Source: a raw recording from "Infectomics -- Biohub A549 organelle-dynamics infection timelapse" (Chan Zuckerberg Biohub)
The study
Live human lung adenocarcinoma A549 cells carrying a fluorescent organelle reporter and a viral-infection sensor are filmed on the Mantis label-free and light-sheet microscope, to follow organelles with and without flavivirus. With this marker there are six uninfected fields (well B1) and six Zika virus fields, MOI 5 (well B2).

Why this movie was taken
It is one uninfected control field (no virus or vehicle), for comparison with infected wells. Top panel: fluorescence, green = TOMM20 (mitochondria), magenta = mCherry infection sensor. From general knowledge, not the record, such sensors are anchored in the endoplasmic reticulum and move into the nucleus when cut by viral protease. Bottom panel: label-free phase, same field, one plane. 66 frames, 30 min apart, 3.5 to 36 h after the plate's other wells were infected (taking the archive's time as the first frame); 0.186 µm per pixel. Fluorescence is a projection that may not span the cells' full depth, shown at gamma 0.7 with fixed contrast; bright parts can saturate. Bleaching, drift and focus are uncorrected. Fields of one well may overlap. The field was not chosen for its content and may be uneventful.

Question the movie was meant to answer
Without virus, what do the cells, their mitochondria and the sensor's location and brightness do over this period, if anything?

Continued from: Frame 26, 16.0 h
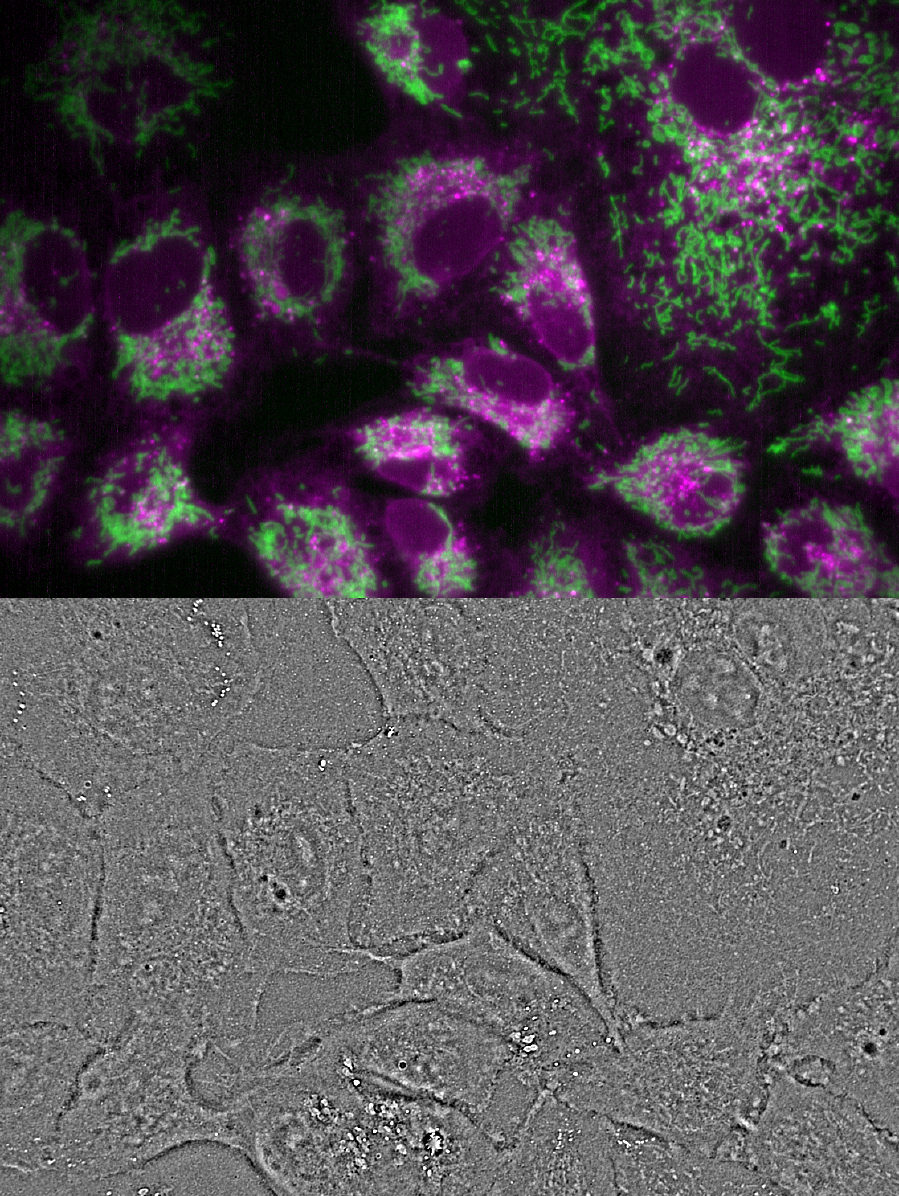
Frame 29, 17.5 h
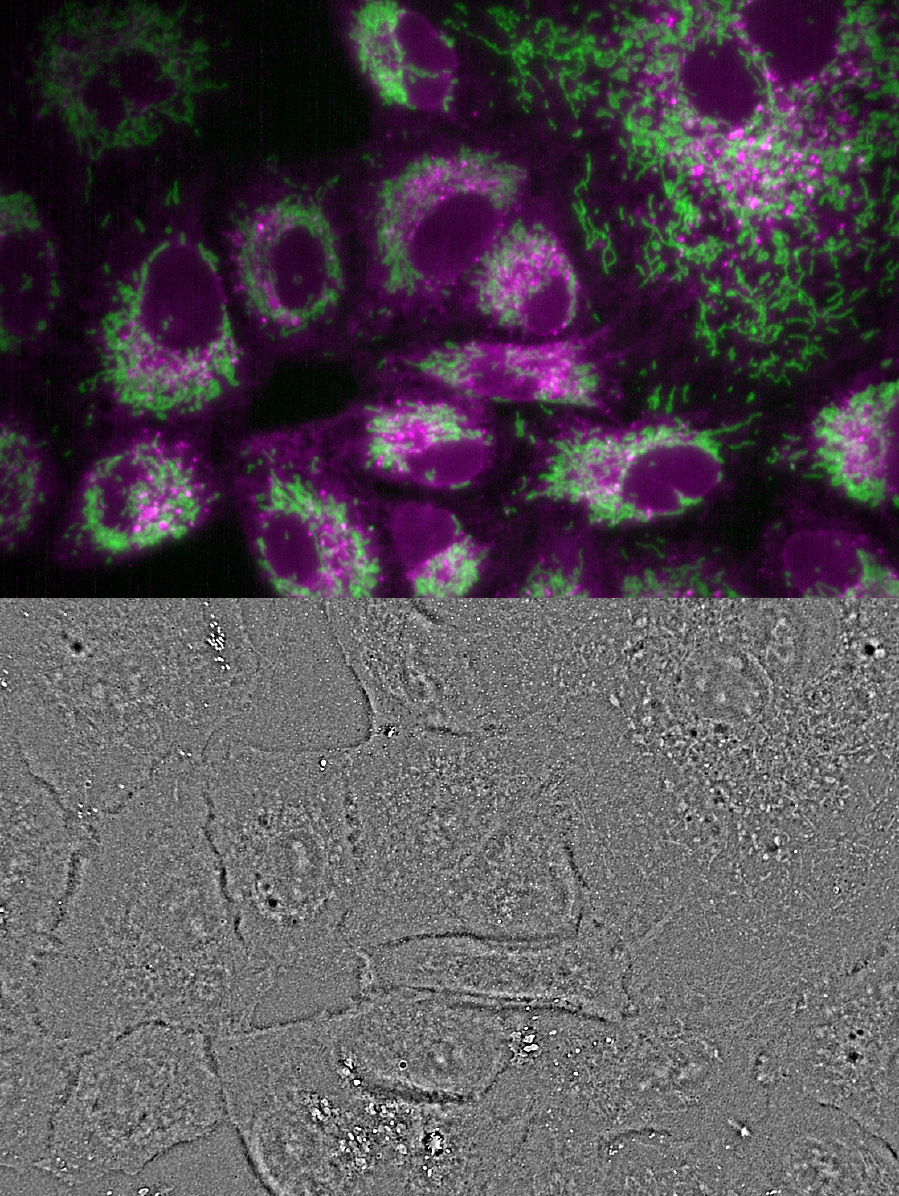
The culture turns from division to rebuilding: no new mitosis is seen, and the fifth division's daughters re-form interphase layouts. By 16.5 h each shows a clearer, evenly sensor-positive nucleus. Their mitochondria shift to the outer sides, so the recent-sister layout sharpens, probably through microtubule transport. The left daughter's nucleus enlarges, but by 17.0 h a notch indents it and persists at 17.5 h with mitochondria inside. The cell is well spread, so squeezing seems less likely here than an uneven post-mitotic envelope or cytoskeletal indentation.

The first division's daughters remodel as a pair: the upper one loses its long tapered end between 16.5 and 17.0 h and becomes compact, while the lower one stretches into a narrow band between neighbours, its organelles now overlying its nucleus. This probably reflects shifting adhesion and tension in a tightening sheet. Nearby gaps narrow as cells spread.

The binucleate cell's outer mitochondria continue to rearrange but remain tubular, without lasting fragmentation.

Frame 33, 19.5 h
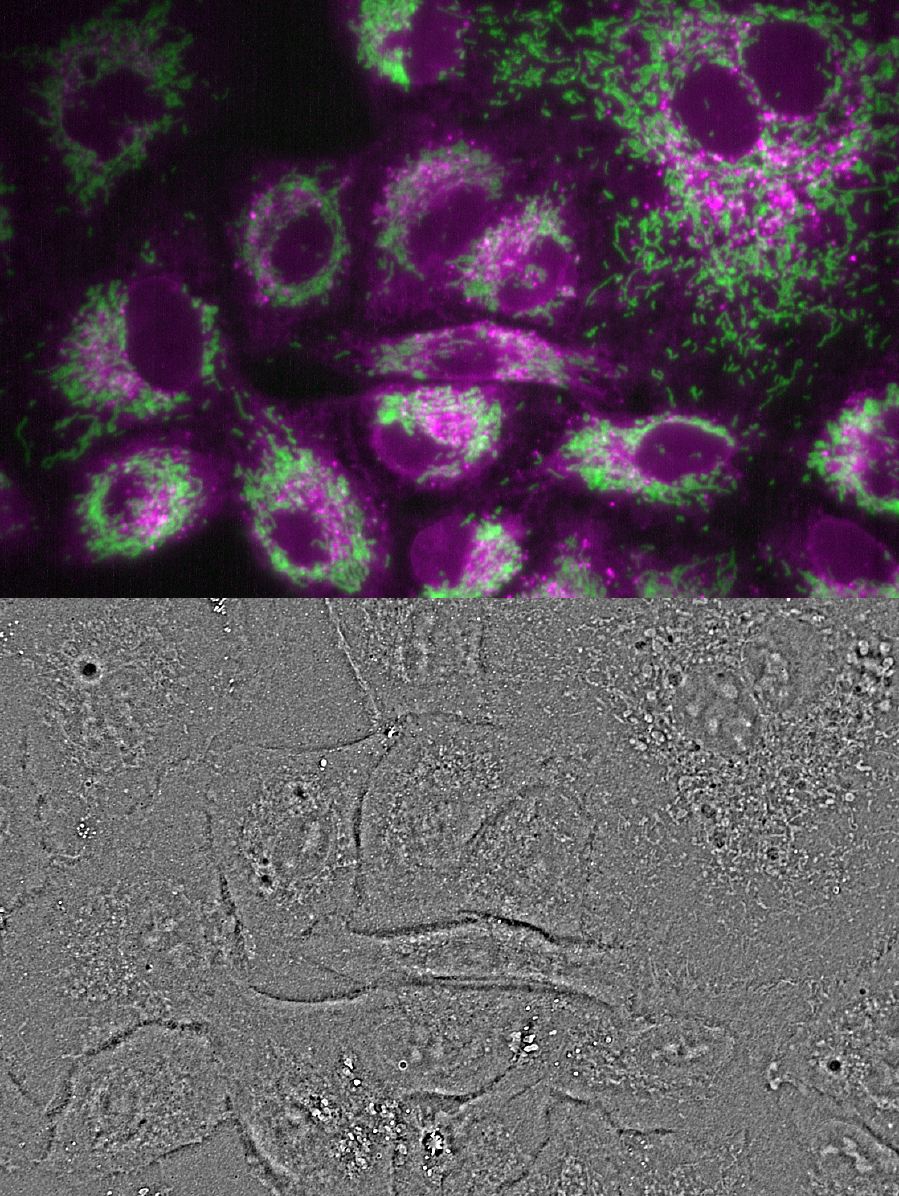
The daughters continue remodelling without a new mitosis. In the fifth division's left daughter, the mitochondria-filled nuclear notch persists through 18.5 h, then gives way to a smooth oval by 19.5 h. A reversible indentation by organelles or cytoskeleton therefore now fits better than the lasting envelope irregularity suggested earlier.

The first division's lower daughter extends a tapering end into the enclosed pocket, with its mitochondria along the same axis, probably on aligned microtubules. Its upper sister gains a cluster of mitochondria and puncta within its nuclear outline, either overlying the nucleus or lodged in a fold. In the fourth division's upper daughter, the nucleus swings to the opposite side of a tightening puncta cluster, perhaps vesicles around the centrosome.

One of the second division's daughters, at the lower left, grows a scalloped margin of small blebs or ruffles from 18.0 to 19.0 h and loses it by 19.5 h, probably a short bout of cortical contraction.

The binucleate cell's outer strands shorten and partly withdraw. Sensor signal brightens by about 15% across the field between 18.0 and 18.5 h, but cell-free background rises too, so this is an imaging change rather than reporter release.

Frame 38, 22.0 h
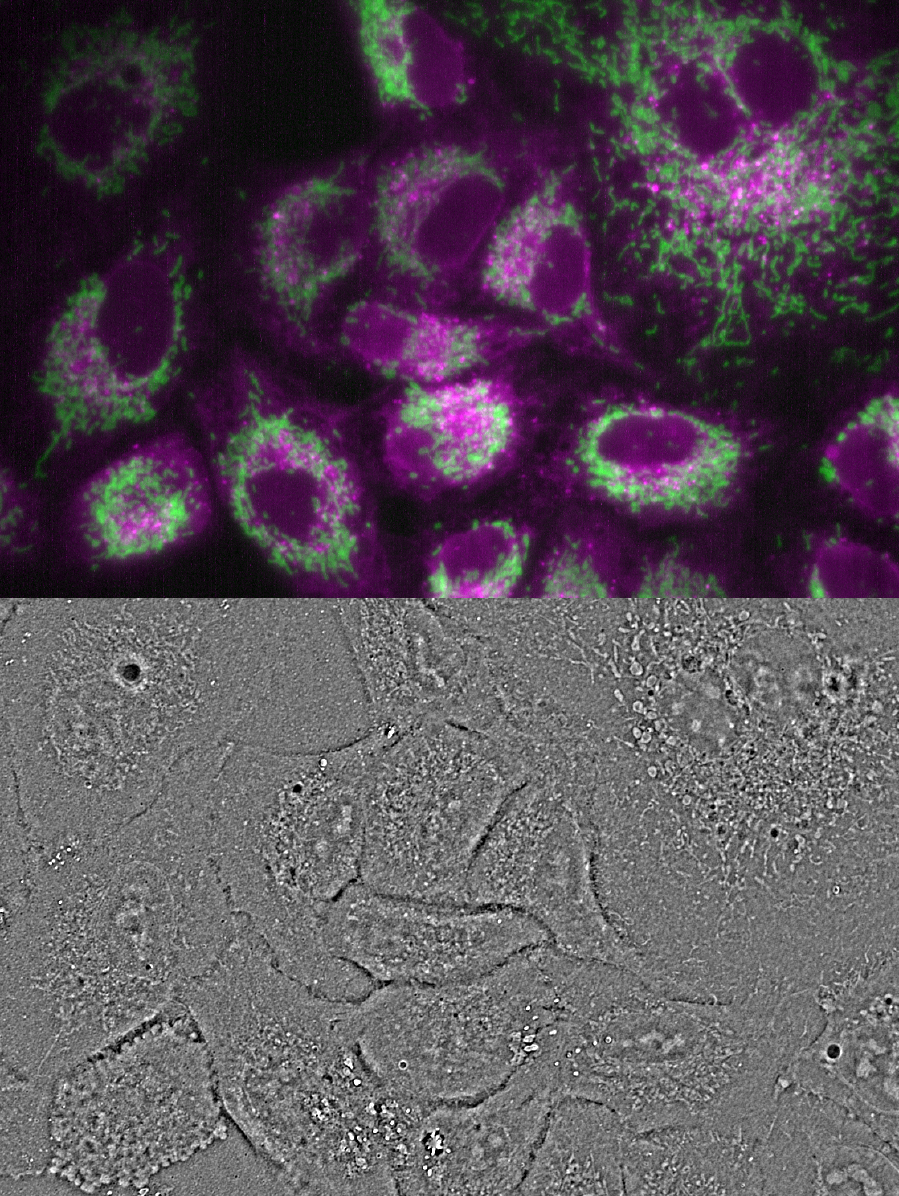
The first division's daughters reverse their earlier elongation. The lower one draws in its long ends and becomes short and broad, its nucleus moving to one end while mitochondria and sensor puncta gather at the other. Cortical contraction and weaker adhesion at the tips probably drive this. In its upper sister, organelles leave the nuclear outline by 20.5 h and the nucleus looks smooth, so they were overlying it or filling a reversible fold; the cell then draws out a pointed tail by 22.0 h.

In the fifth division's left daughter, mitochondria move from one side to encircle the nucleus by 21.0 h, erasing the recent-sister layout about five hours after division.

The lower-left cell turns scalloped a second time: its margin, smooth at 19.5 and 20.0 h, blebs or ruffles again from 20.5 h and its surface looks grainier, while its mitochondria compact over the nucleus. It is probably contracting and thickening once more; early stress cannot be excluded, and the earlier reversal argues against entry into mitosis.

The binucleate cell's outer mitochondria lengthen into tubules again. No cell divides, and even nuclear sensor signal shows no clear general rise.

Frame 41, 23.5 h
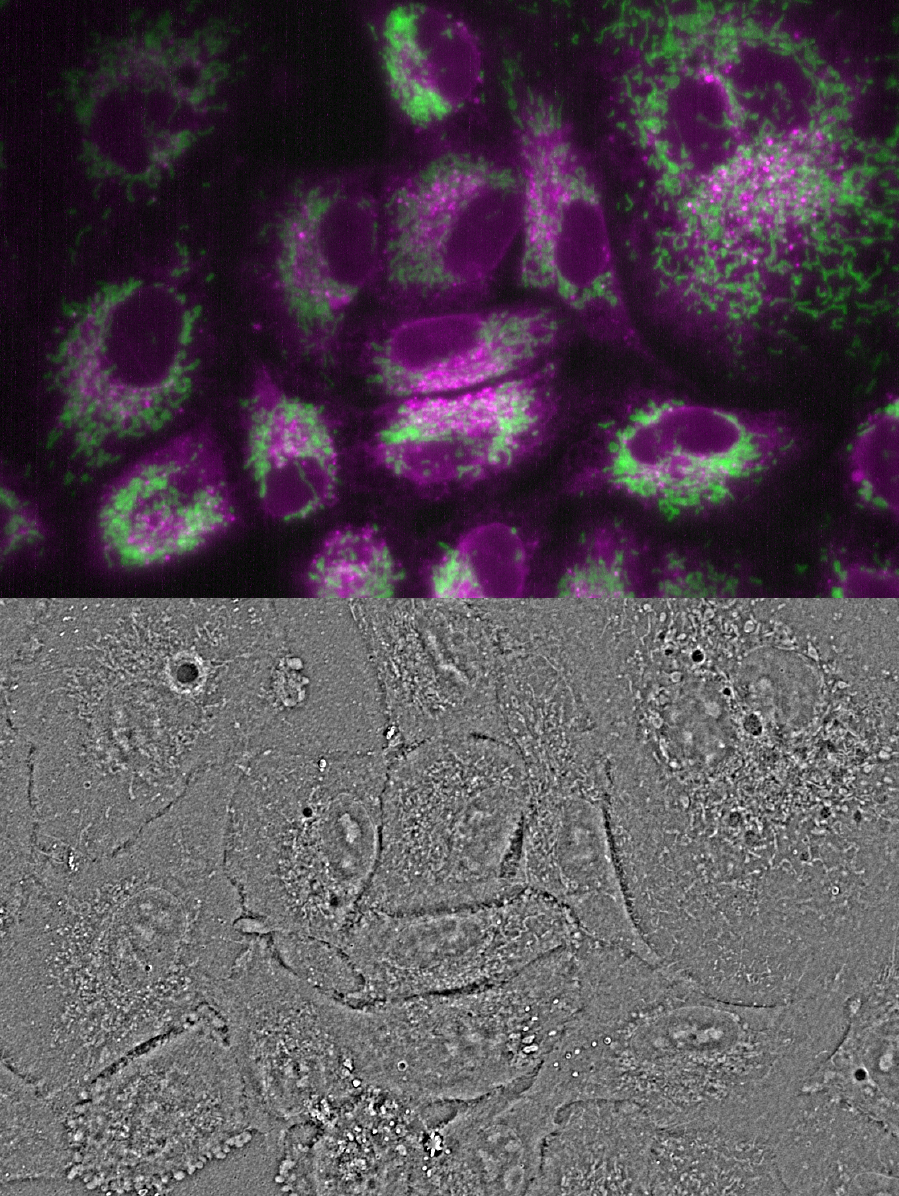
The culture resumes dividing after about six quiet hours, with a sixth mitosis in the cell beside the scalloped lower-left one. That cell is flat with ringed tubules at 22.0 h. By 22.5 h it is round, with short mitochondria around a centre lacking even sensor signal, and by 23.0 h it is two small daughters. By 23.5 h the upper daughter has a sensor-positive nucleus again, facing its sister with most mitochondria behind it, repeating the recent-sister layout.

The scalloped cell stays attached, its margin still blebbed or ruffled, while its mitochondria open from a compact mass into a ring. Three hours of this second bout without rounding makes mitosis unlikely; recurrent cortical contraction or mild stress fits better.

The first division's upper daughter polarises: it pushes a mitochondria-filled extension between the central cells and the binucleate cell, its nucleus behind and a thin tail still anchored at the rear. Its lower sister and the cell below lengthen in parallel, gathering sensor puncta along their facing sides, probably as contact realigns their microtubules.

In the fifth division's left daughter, a mitochondria-lined notch reappears in the nucleus, supporting recurrent indentation. Even nuclear signal shows no clear general rise.

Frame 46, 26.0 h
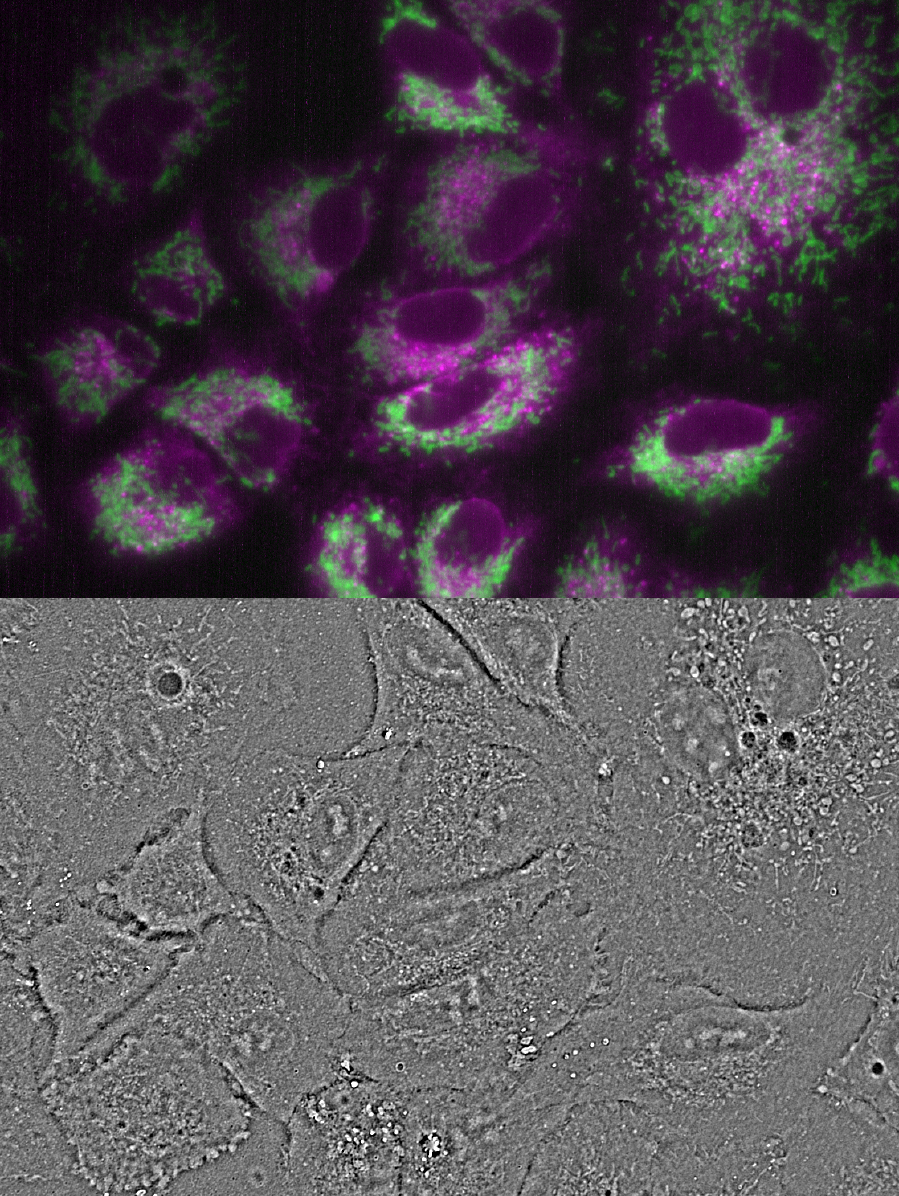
A seventh mitosis and one cell's directed migration dominate this interval. The large cell above the scalloped one is flat at 25.0 h, round by 25.5 h with mitochondria around a centre lacking even sensor signal, and two small re-spreading daughters by 26.0 h. Another cell, mostly beyond the field edge, is flat at 23.5 h, rounded at 24.0 h and two flattening bodies by 24.5 h, so it probably divides as well; being half hidden, it is left out of the count.

The migrating cell is the first division's upper daughter, some 14 h after its birth. It moves between the central cells and the binucleate cell toward the upper cell, stretching a long tail behind its nucleus. Between 25.0 and 25.5 h the tail releases, leaving a small mound holding a few mitochondria that nearly vanishes by 26.0 h. Actomyosin tension probably overcame the rear adhesions, so detachment was abrupt after slow stretching; the mound is either retracting tail or a shed fragment.

The notch in the nucleus of the fifth division's left daughter smooths again by 24.5 h. Below the first division's lower daughter, mitochondria clear from over the neighbour's nucleus and ring it. The binucleate cell's nuclei look clearer, probably because organelles moved aside. The scalloped cell remains attached.

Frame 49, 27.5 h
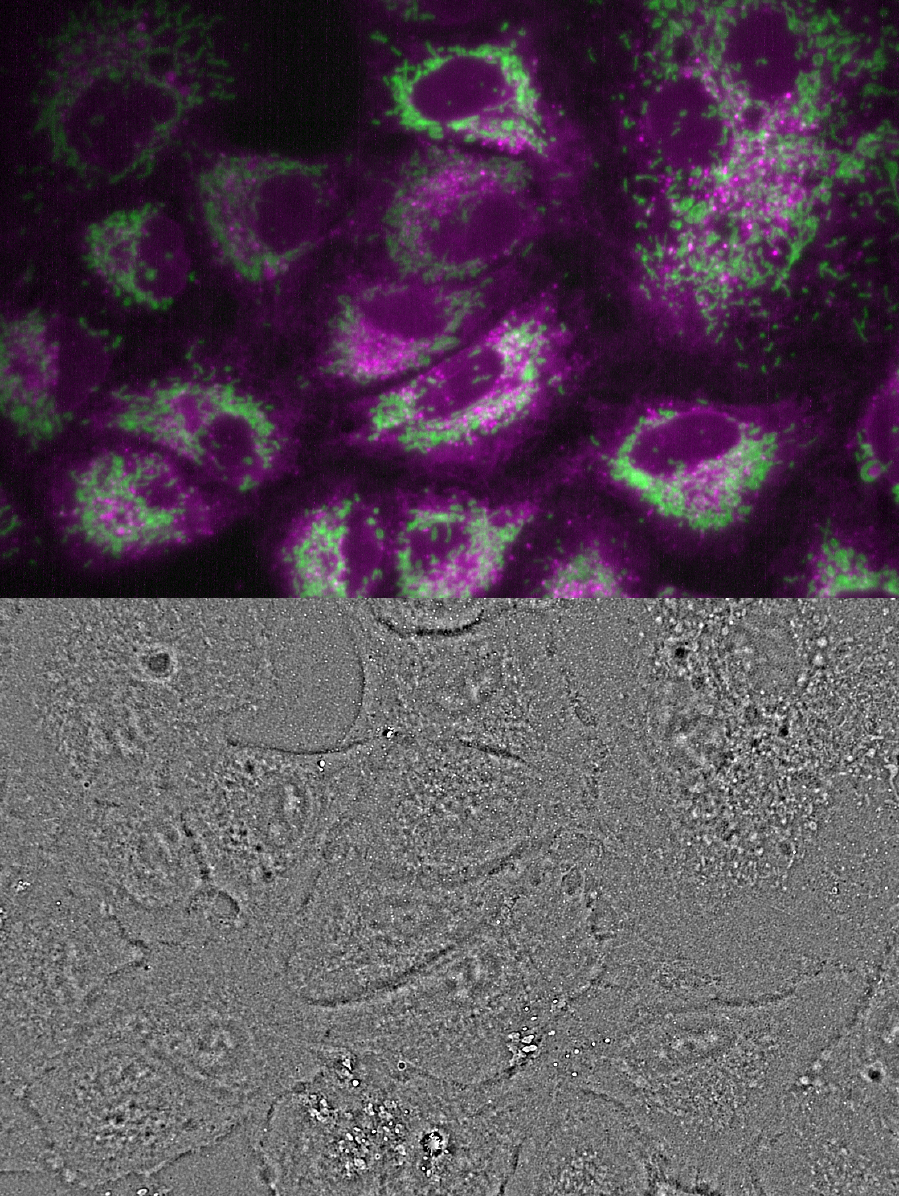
The seventh division's daughters re-spread. At 26.0 h they were compact and edged by gaps. By 26.5 h they had flattened and the gaps had narrowed, and by 27.5 h each shows longer mitochondrial tubules and an evenly sensor-positive nucleus. They also move apart, and both hold most mitochondria on the same side of the nucleus, so the mirror-image layout is common but not obligatory after division.

The scalloped cell looks flatter, but small scallops remain along its lower margin at 27.5 h and softer phase focus hides detail, so its contraction has eased at most. The upper cell's mitochondria shift from a cap below the nucleus to a ring by 27.0 h, as the migrating daughter beside it withdraws toward the field edge and its own nucleus moves inward; changing contacts probably reposition both.

Mitochondria now cross several nuclei at once, and sensor signal brightens by about a quarter across the field between 26.0 and 27.5 h. This synchrony suggests a focus or imaging shift, revealing organelles beneath nuclei, rather than transport or reporter release. No new mitosis or death is seen.

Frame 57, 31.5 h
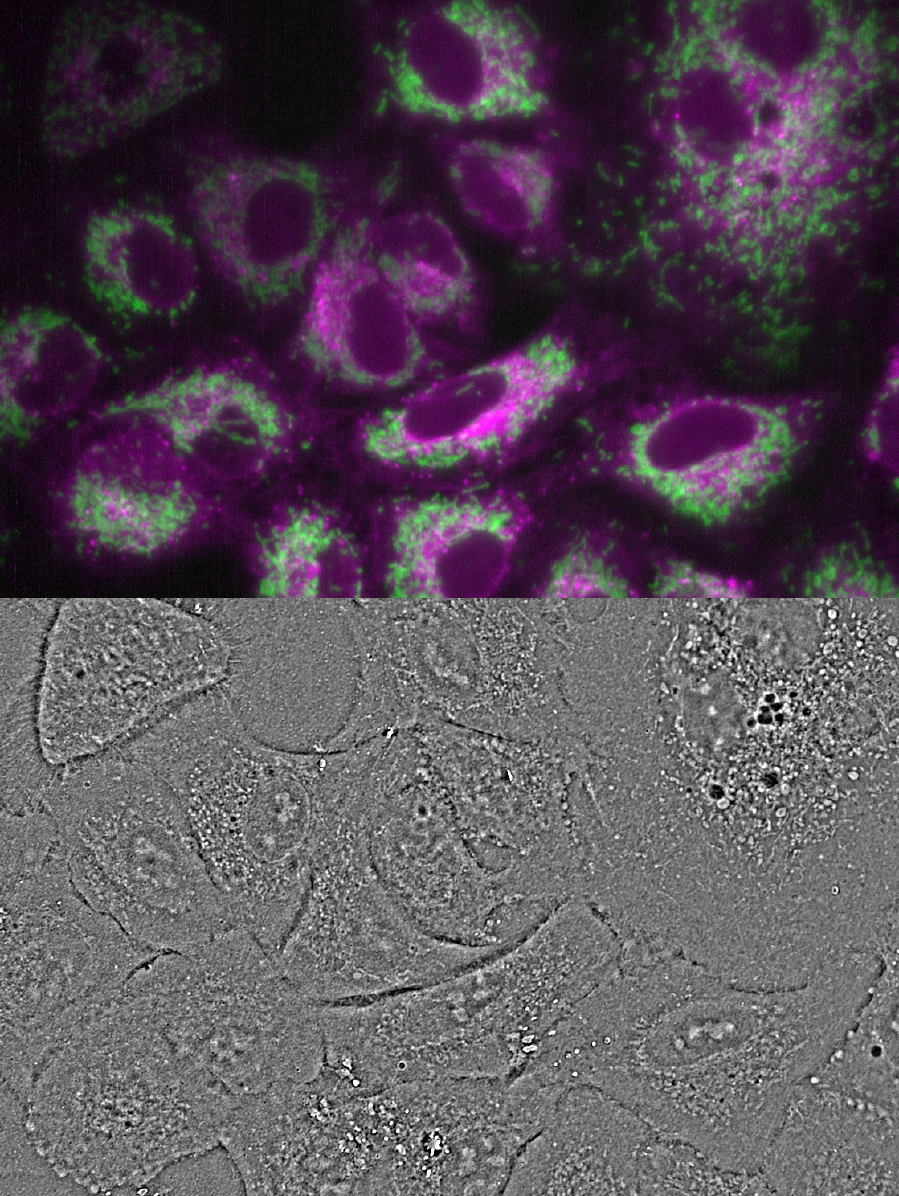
Cycling continues with an eighth mitosis, and a ninth cell probably enters. The cell below the upper cell, the right-hand member of the original central pair, is flat at 28.0 h with organelles gathering over its nucleus, rounded at 28.5 h and two compact daughters by 29.0 h. They flatten over the next two hours, each regaining an evenly sensor-positive nucleus beside a cluster of puncta. At 31.5 h the upper-left cell abruptly pulls in its margin, leaving retraction fibres, and its short mitochondria surround a dark centre lacking even sensor signal.

The upper member of the elongated pair turns its nucleus upright and broadens, probably as contacts realign. The lower member concentrates sensor in a patch beside its nucleus from 30.5 h, at least 1.4-fold brighter than at 29.5 h. Mitochondria are sparse within the patch, so it is probably gathered ER or vesicles rather than generally thicker cytoplasm, and nuclear signal does not rise to match. A curved sensor line across the nucleus, probably an ER-lined fold, is already present at 28.0 h.

The lower-left cell's margin is clearly scalloped again from 28.0 to 31.0 h and smoother by 31.5 h. The binucleate cell sends mitochondria into the adjacent space; its round phase-dark bodies, present on and off since the start, persist, and some exclude both markers, so they are probably vacuoles or lipid droplets.

